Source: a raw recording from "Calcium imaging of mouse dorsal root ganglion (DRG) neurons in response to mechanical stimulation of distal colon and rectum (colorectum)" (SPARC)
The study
The authors remove the mouse colorectum with its spinal nerves and T12 to S1 dorsal root ganglia (DRG), keep them in warm Krebs solution, stimulate the colorectum mechanically or chemically, and image the ganglia to find which neurons respond and where they lie.

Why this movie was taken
It is one of many recordings made to survey responses ganglion by ganglion; it was not selected for what it shows and may be uneventful. It films the S1 DRG of mouse 20201006 (saline group), live and still connected to the colorectum. VGLUT2 sensory neurons express the calcium sensor GCaMP6f (brighter when calcium rises). Widefield. The file name gives the stimulus: graded colorectal distension, steps from 15 to 60 mmHg; onset times are not recorded. Only a small share of a ganglion's neurons serve the colon. Left: fluorescence, reduced in size. Right: the same field aligned, showing each spot's rise over baseline relative to its surroundings (black none, white 6%), lightly smoothed; it hides field-wide changes, and focus shifts, movement, debris or dust can light it up. 175 frames, one in 7 of 1225, so brief events can be missed. No time stamps (complete recordings of this series last about 30 to 35 s); scale not recorded.

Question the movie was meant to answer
Do any neurons in this ganglion change their calcium signal during colorectal distension, and if so, which, where and when?

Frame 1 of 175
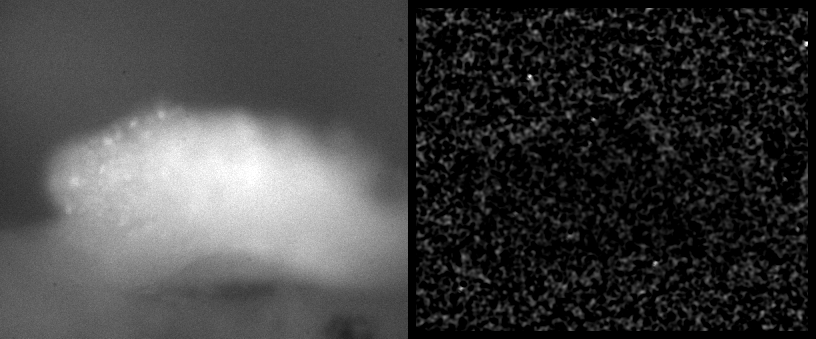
This S1 dorsal root ganglion holds the cell bodies of sensory neurons, each with one axon branch running to the periphery and another to the spinal cord. A few of them innervate the colorectum. When distension stretches the gut wall, mechanosensitive endings there depolarize and fire. From other work, spikes reaching the soma open voltage-gated calcium channels, and GCaMP6f brightens within tens to hundreds of milliseconds, then fades over roughly a second as calcium is pumped out or sequestered. Graded pressure should therefore recruit low-threshold afferents first and high-threshold, probably nociceptive, ones later. VGLUT2 marks most glutamatergic sensory neurons, so the sensor reports many cells with no link to the colon.

At this moment the ganglion appears to be at rest. Round somata stand out individually only at one tapered end and along the adjoining upper margin; their steady glow probably reflects resting calcium and sensor abundance, not firing. Elsewhere, out-of-focus fluorescence from stacked neurons merges into a haze that could hide responders. The rise-over-baseline map shows mostly noise, and its few bright specks include several outside the ganglion and none that clearly matches a resolved soma, so none can be called a neuronal response. Whether distension has begun cannot be told.

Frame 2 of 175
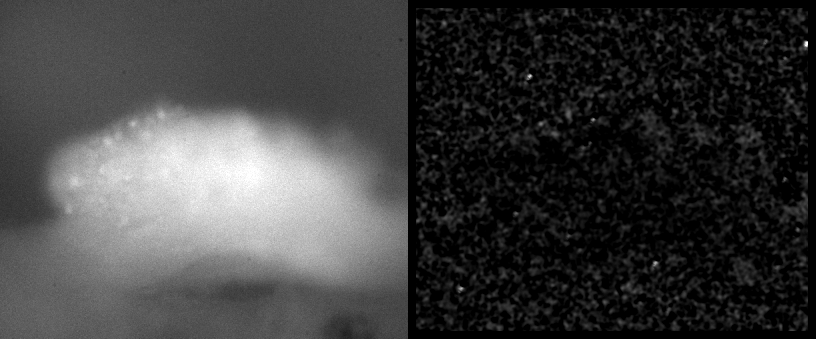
The ganglion still appears to be at rest, with no clear calcium response across this interval, probably about 0.2 s if this recording has the usual length. That is long enough for a burst of spikes to begin raising GCaMP6f fluorescence in a soma, yet the resolved neurons at the tapered end keep nearly the same glow.

One soma on the upper margin, in the row of separately visible cells, coincides with a faint new spot in the rise map. It could be the start of a small calcium rise, but it is weak and seen only once. A slight focus or tissue shift could produce it too, since several neighbouring somata look a little crisper. It remains a candidate only.

The brightest specks stay fixed in place, some of them outside the ganglion, which suggests dust or debris rather than firing neurons. Nothing here shows whether the colorectum is being stretched yet.

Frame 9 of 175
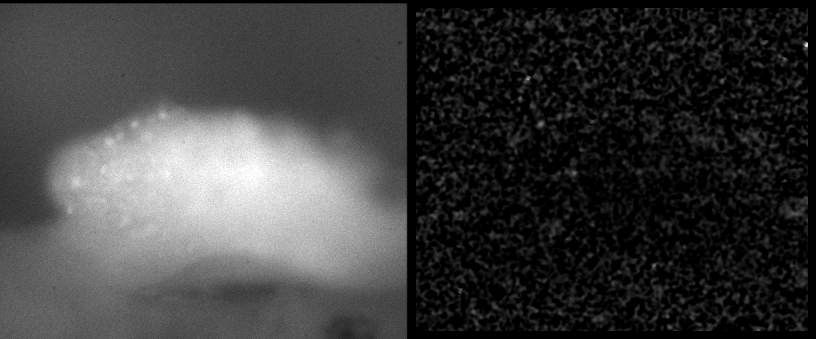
The ganglion is displaced near the end of this interval by about a third of a soma's width, within one or two sampled steps, and then stays there. This is probably the first and lowest pressure step, near 15 mmHg, pulling on the attached nerves: other recordings of this series, from this ganglion and from another mouse, shift at the same moment, which bath flow or chance drift would not explain. In a related preparation each step lasts 5 s (PMC6513768), so the stretch should still be on.

No neuron answers convincingly yet, though only a few tenths of a second have passed. The candidate soma on the upper margin was already faintly raised before the shift, so stretch did not start its change, and it lies on the ganglion's edge, where displacement easily mimics a signal. A soma further inside, after a faint earlier flicker, begins to brighten as the ganglion moves. It could be a low-threshold afferent beginning to fire, or a cell brought into better focus by the same pull. A diffuse patch on the far upper flank is barely above noise and has no cell outline.

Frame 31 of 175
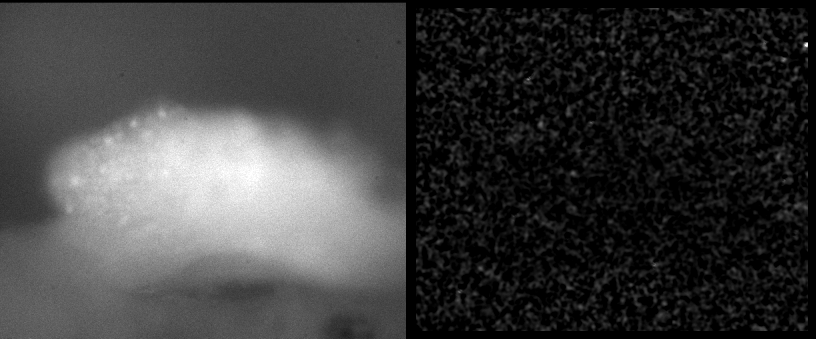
The neuron further inside the ganglion keeps brightening while the ganglion is held in its displaced position, probably throughout the first pressure step. It climbs over about 3 s and then dims over the last second or so, before the hold ends. Its contrast against surrounding tissue rises by about a third, against about a twentieth in nearby resolved somata, and the rise fills one soma. A low-threshold afferent firing slowly at about 15 mmHg and then adapting could do this, since summed GCaMP6f transients give a slow, smooth rise. Displacement does not explain the later dimming, because the ganglion barely moves while it occurs.

Focus still might: several neighbouring somata lose a little contrast toward the end too, though much less. The rise is only about 2% of local fluorescence, much of which is haze from other cells. The upper-margin soma stays raised over the same period and also weakens late, but it was brightening before the displacement and sits on the moving edge. The inner soma is therefore a real candidate for a stretch response, though one step cannot establish it. The far-flank patch stays at noise level, with no identifiable cell.

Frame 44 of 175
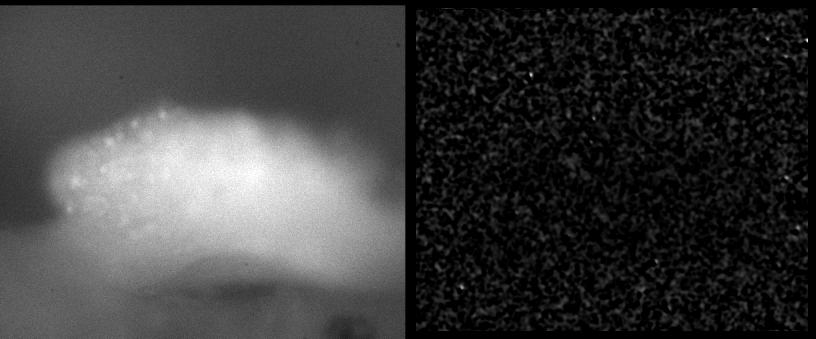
The first pressure step probably ends and the second, near 30 mmHg, begins within this interval. The ganglion relaxes slightly, rests for probably a second and a half, then is pulled further than before and stays there. The interval and the growing pull suit a graded distension transmitted through the nerves, and other recordings of this series shift at the same moments. The brightest specks, including those in the bath, lie on dust marks and change as the tissue moves past them, so they are not neurons.

The inner soma falls back to about its starting contrast during the rest and does not brighten again when the ganglion is pulled. A low-threshold stretch afferent should answer a stronger stretch more, so this weakens it as a responder, although it may have moved out of focus or adapted. The upper-margin soma fades during the rest and brightens partly with the second pull; lying on the edge, it may simply follow displacement. The glow on the far flank disappears as the ganglion is pulled, again with no cell outline, so it too reflects position and not firing.

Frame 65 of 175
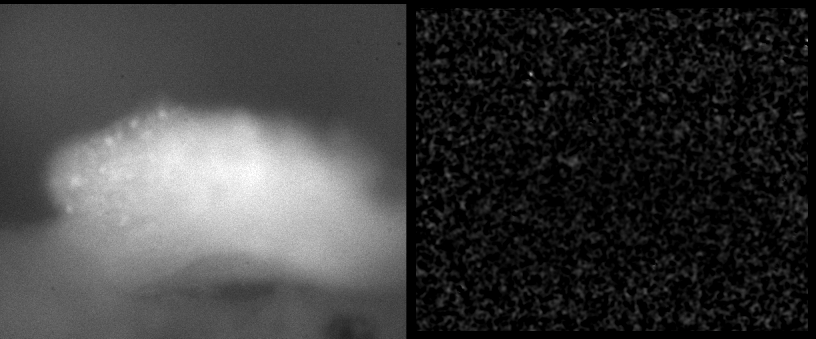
The ganglion is held in its displaced position for almost the whole interval, probably the second pressure step, without a clear response from any resolved soma. Probably 4 s of steady stretch is long enough to see sustained firing in low-threshold afferents and in those recruited near 30 mmHg. The inner soma stays at or below its starting contrast, so it does not repeat its earlier brightening. The upper-margin soma remains weakly raised while the ganglion is held, which fits displacement at the edge as well as firing.

A diffuse patch in the inner ganglion, where resolved somata give way to haze, shows faintly several times and is present at the end. Deeper neurons firing sparsely could look like this, but it has no cell outline and flickers little above noise.

At the very end the ganglion starts back toward its starting position and the specks on the dust marks fade together. About 5 s after the pull began, this is probably the pressure being released.

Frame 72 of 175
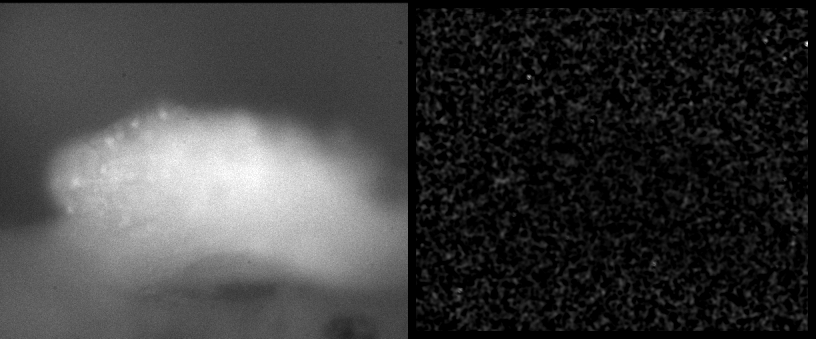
The ganglion rests near its starting position through this interval, probably in the gap between two pressure steps, and its neurons show no convincing calcium response. It completes its return in the first frame and then holds still for probably a second or more, which fits a switched pressure better than restless bath flow. The specks on the dust marks stay weak for most of this rest. Their faint brightening in the last frames comes from the rise map's smoothing over time, not from tissue movement yet.

The diffuse patch in the inner ganglion fades during the rest, but without a cell outline its loss cannot be read as a neuron clearing calcium after firing. The far-flank glow returns while the ganglion is back and weakens at the end, as expected of light that depends on position. A faint patch near the resolved somata of the tapered end appears only in the last frames, too weak to call.

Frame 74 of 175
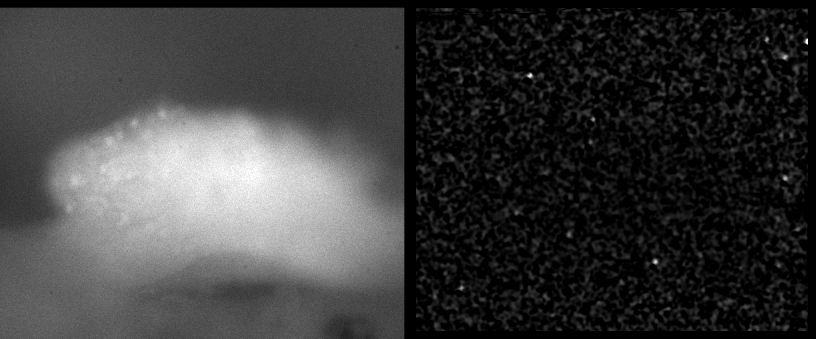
The ganglion moves abruptly, by about half a soma's width, and no neuron answers yet with a convincing calcium rise. Most of the displacement happens within one sampled step, probably about 0.2 s, and the tissue then holds nearly still. That is too fast for passive relaxation, or for a colonic smooth-muscle contraction, which usually develops over seconds. It is probably the third pressure step, near 45 mmHg, pulling on the nerves: it is a larger pull than the earlier ones, and other recordings of this series jump at the same moment.

The specks that brighten together lie in the bath as well as over the ganglion. Those over the ganglion are small, sharp points on dust marks, not soma-sized signals. The faint patch beside the resolved somata of the tapered end fades. Pressure this high should recruit high-threshold, probably nociceptive, afferents as well as low-threshold ones, and GCaMP6f in any that have just begun to fire could still be rising.

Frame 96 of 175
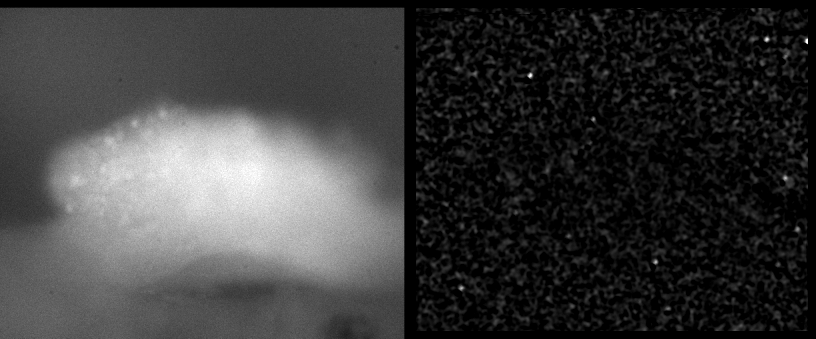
One patch among the resolved somata of the tapered end brightens midway through what is probably the third pressure step. It appears about 2.7 s after the pull began and persists, with some fluctuation, for the remaining 2 s, weaker in the last frame but not lost. The ganglion is held still throughout, so displacement does not explain its onset. A high-threshold afferent that starts firing only after a few seconds of strong stretch could produce it, especially one slightly below the focal plane, since the patch spreads wider than one resolved soma. It is weak, about 1% of local fluorescence, because glow from stacked cells dilutes it, and a slow local focus change cannot be excluded.

No resolved soma shows a sharp rise after the pull. Low-threshold afferents should answer within the first second, as one neuron in another ganglion of this series does, so few or none seem to be in focus here.

The specks on the dust marks persist and so confirm that the ganglion stays displaced; the points over it lie on dust too.

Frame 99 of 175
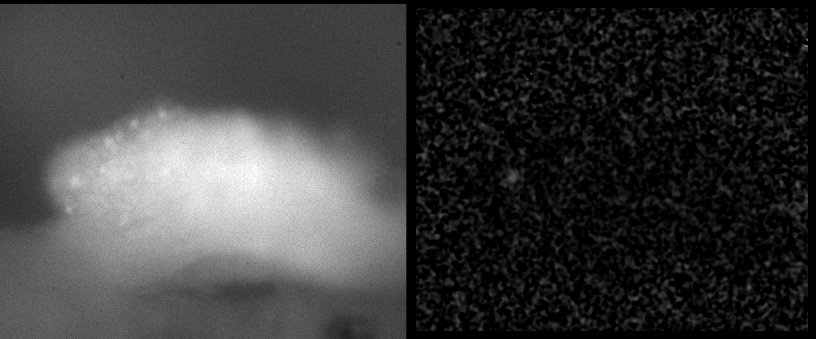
The ganglion swings back toward its starting position within probably half a second, about 5 s after it was pulled, as the specks on the fixed dust marks fade together over tissue and bath alike. This is probably the release of the third pressure step; other recordings of this series swing back at the same moment.

The patch among the resolved somata of the tapered end does not vanish with the stretch. It had been present through the late part of the hold and is now at its clearest, more compact than before and well above the surrounding noise. GCaMP6f in a neuron that fired during the stretch should outlast it by some tenths of a second, so this is compatible with a high-threshold afferent. Bright neighbours do not change with it, which favours a local source. Focus may shift as tension goes, however, and the patch still does not clearly fill one soma. It remains the best current candidate, unproven. A calcium transient should fade over the next second or so.

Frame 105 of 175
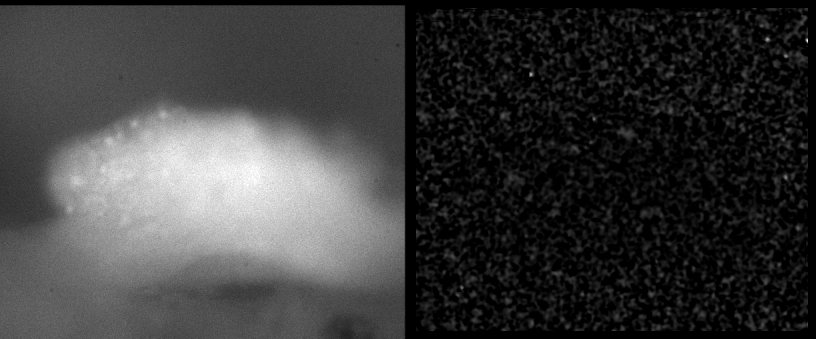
The candidate patch among the resolved somata of the tapered end loses most of its signal within probably half a second of the pressure being released, then returns more weakly toward the end. A neuron that stops firing when the colorectum relaxes and then clears its calcium would behave much like this. The patch had begun while the ganglion was held still, so movement alone does not account for it. It never filled a single soma, though, and the weak return during rest is not what one clean burst gives, so it is not a confirmed response.

The ganglion rests near its starting position for about a second, then begins to move again in the last sampled step, as specks on the dust marks, including those in the bath, reappear together. This timing fits the gap between pressure steps. A diffuse patch in the hazy inner ganglion, below the upper margin, shows at that moment. Deeper neurons beginning to fire might look like this, but its coincidence with movement makes focus or displacement more likely.

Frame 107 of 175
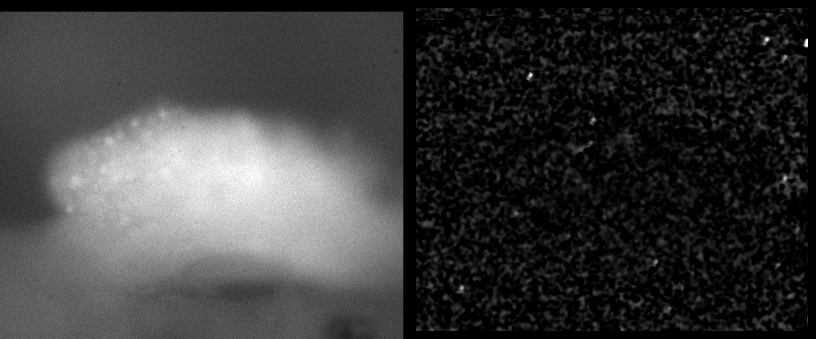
The ganglion is pulled away from its resting position again, further than at any time so far, nearly a soma's width beyond its position at rest. Most of the shift comes within one sampled step, probably about 0.2 s. This is probably the fourth and strongest pressure step, near 60 mmHg: each pull has been larger than the last, as graded distension acting through the nerves would produce, and other recordings of this series jump at the same moment. No neuron shows a convincing calcium rise with it yet.

The specks on the dust marks strengthen together, in the bath as well as over the ganglion. A thin streak in the inner ganglion lies on two neighbouring dust marks, so it is neither a soma nor a nerve fibre. The diffuse inner patch stays faint and does not build, which weakens the idea of deeper neurons starting to fire there. The tapered-end patch is weaker now. Afferents that were just recruited could still be brightening.

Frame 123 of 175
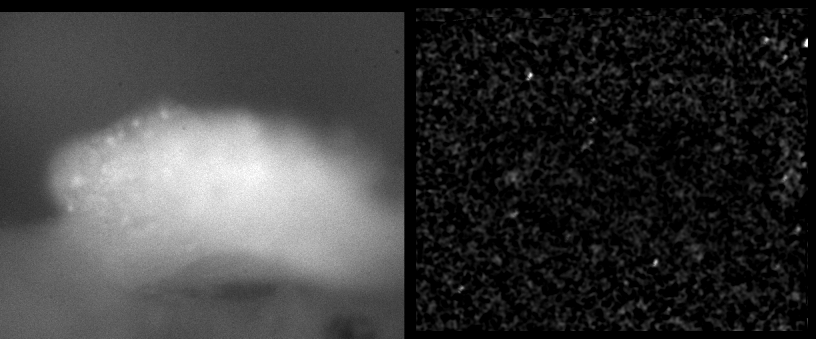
The tapered-end patch brightens again near the end of this interval, about 3 s into what is probably the strongest pressure step, while the ganglion is held still. It had appeared at a similar delay during the previous step. Recurrence at the same place and delay in two successive strong stretches is what a slowly recruited high-threshold afferent could give, and displacement does not explain an onset that comes seconds after the tissue stopped. It is present in the last three sampled frames, weakly, still without a soma outline. Resolved somata become a little crisper around this time, so a focus change remains possible.

No resolved soma shows a sharp rise in the first seconds after the pull, so low-threshold afferents again seem absent from the focal plane or too quiet to detect. The inner soma stays below its early brightness even at this pressure. The inner-ganglion patch flickers and sinks into noise, which argues against sustained firing there. The streak nearby and the brightest specks stay fixed on dust marks, as expected while the ganglion remains displaced.

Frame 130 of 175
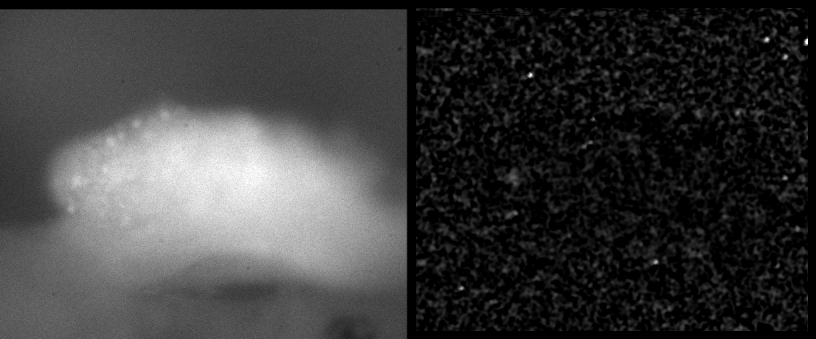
The tapered-end patch stays bright for the first few sampled frames, weakens, and strengthens again at the end, so it spans most of the remainder of what is probably the fourth pressure step. Irregular firing in one high-threshold afferent could produce this course. It remains diffuse and only modestly above noise, and its final strengthening coincides with the ganglion starting back toward its resting position, so that part may be movement.

A smaller, elongated spot well below it lies beside a dust mark and follows the ganglion's displacement, so it is not a second neuron and says nothing about shared input.

The inner soma brightens slightly for about a second and fades as the step ends. That could be weak firing under strong stretch, but it is much smaller than its early change and close to noise. Other resolved somata keep their resting glow. The partial return at the end, about 5 s after the pull began, probably marks the start of pressure release.

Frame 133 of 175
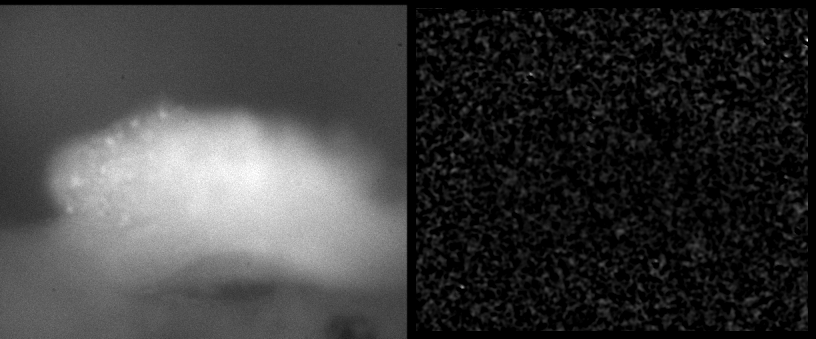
The ganglion completes its swing back toward the starting position in probably half a second, as the specks on the fixed dust marks, in the bath and over the tissue, shrink together until only remnants are left. This is probably the release of the strongest pressure step; other recordings of this series return at the same moment.

The patch among the resolved somata of the tapered end is still present one sampled frame into this interval, fainter in the next and nearly lost by the end. It has now twice begun seconds into a strong stretch, outlasted it briefly and faded once the pressure was released. GCaMP6f in a high-threshold afferent that stops firing as the colorectum relaxes could clear at about this rate. Its fading alone could equally be movement or focus; its two onsets during still holds are the better evidence for firing. The elongated spot below it goes sooner, as expected of a dust mark. No other neuron shows a calcium rise that outlasts the stretch.

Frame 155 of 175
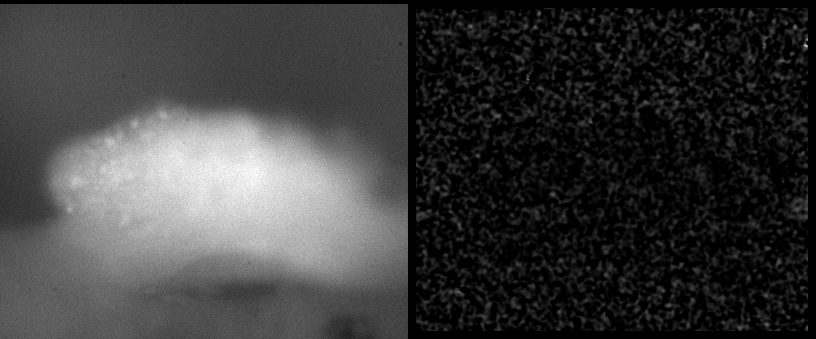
The ganglion rests near its starting position for probably about 4 s, and no neuron raises its calcium detectably. The resolved somata at the tapered end and along the upper margin keep their resting glow, and only remnants of the dust-mark specks flicker. Four pulls of increasing size have now come and gone, so the graded distension is probably finished and the colorectum relaxed. The quiet therefore shows little ongoing firing or after-discharge in the neurons in focus.

The patch among the tapered-end somata stays close to noise now that the stretch is off. A stretch-driven afferent should fall silent like this, so its absence does not count against it, though a source that depends on focus under tension would also disappear.

The glow where the far flank meets the edge of view is back with the ganglion near its starting position, still without a cell outline. A second faint patch lower on that flank comes and goes at noise level and is gone by the end, so neither counts as a response. Sparse spiking, or active neurons within the haze, could still be missed.

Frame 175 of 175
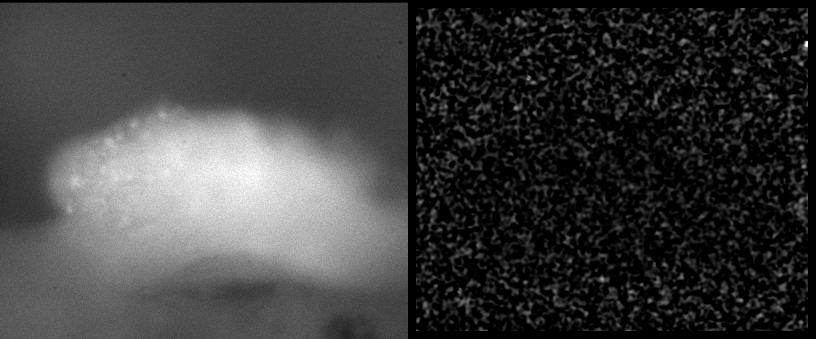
The recording ends with the ganglion's neurons at resting calcium, probably several seconds after the last pressure step: no resolved soma at the tapered end or along the upper margin brightens convincingly, and none of the earlier candidates clearly returns. The final rise in speckle covers bath and tissue alike, so it is noise and not many neurons firing together. The far-flank glow persists without a cell outline. The ganglion makes only slight shifts as it settles.

Across the movie, no neuron gives a clear response to every pressure step. Two weak candidates remain. The inner soma brightened during the first, lowest step only, which is not how a low-threshold afferent should behave at rising pressure. The tapered-end patch brightened about 3 s into each of the two strongest steps, as a slowly recruited high-threshold afferent below the focal plane might, but it never showed a soma outline. Probably few colonic afferents lie in focus: in a related preparation only about 8% of responding colorectal neurons were in S1, against about 91% in L6 (PMC6513768). Responders in the haze and very brief events remain possible.

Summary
The S1 ganglion holds sensory neurons, a few of which innervate the colorectum. Stretch should make their gut endings fire; from other work, spikes reaching the soma admit calcium, which GCaMP6f reports. Assuming a 35 s recording, the ganglion was pulled from rest four times, each time further, for about 5 s: at about 1.4 to 6 s (frames 8 to 31), 8 to 13 s (40 to 65), 14 to 19 s (73 to 97) and 21 to 26 s (106 to 130). These are probably the four distension steps, 15 to 60 mmHg, acting through the nerves. An inner soma brightened slowly during the first step only. A diffuse patch among the tapered-end somata brightened about 3 s into the third and fourth steps (from frames 86 and 121) and faded after each release. Other resolved somata kept a nearly steady glow, and the last 8 s or so were quiet.

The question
No neuron gave a proven response to distension, but two weak candidates are timed to it. The tapered-end patch is the better one: it twice arose while the ganglion was held still under strong stretch, as a slowly recruited high-threshold afferent below the focal plane might. It reached only about 1% of local fluorescence, more weakly the second time, and never filled one soma. The inner soma rose about 2% at the lowest pressure, far more than its neighbours, then failed to repeat, which does not fit a low-threshold afferent unless it adapted or left focus. The upper-margin soma began to brighten before the first step and sits on the moving edge. The brightest specks, a streak in the inner ganglion and a spot below the patch lie on dust marks. Strong, step-following responses in resolved somata are unlikely: a neuron in a T13 ganglion of this series brightened at all four steps, by 2 to 13%, and nothing in focus here does. The haze could hide others.

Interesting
1. The ganglion's own displacement records the stimulus. I am confident, because other recordings of this ganglion and one from another mouse shift at the same frames, and a related preparation used 5 s steps of 15, 30, 45 and 60 mmHg (PMC6513768). The pressures assigned to each pull are inferred from order and size. A logged pressure trace would settle this.

2. The tapered-end patch may be one high-threshold afferent recruited late in strong stretch. My confidence is low to moderate, since two weak recurrences could still come from focus creeping under tension. Refocusing deeper and repeating the 45 and 60 mmHg steps with all frames, a calcium-insensitive reference dye and retrograde colon label would decide.

3. Few responders fit the anatomy: in that preparation S1 held about 8% of responding colorectal neurons and L6 about 91%. Poor sensor performance is a less likely reason, because somata at other depths of this ganglion do change. Stimulating the nerve at the end of the recording would show whether these cells can respond.

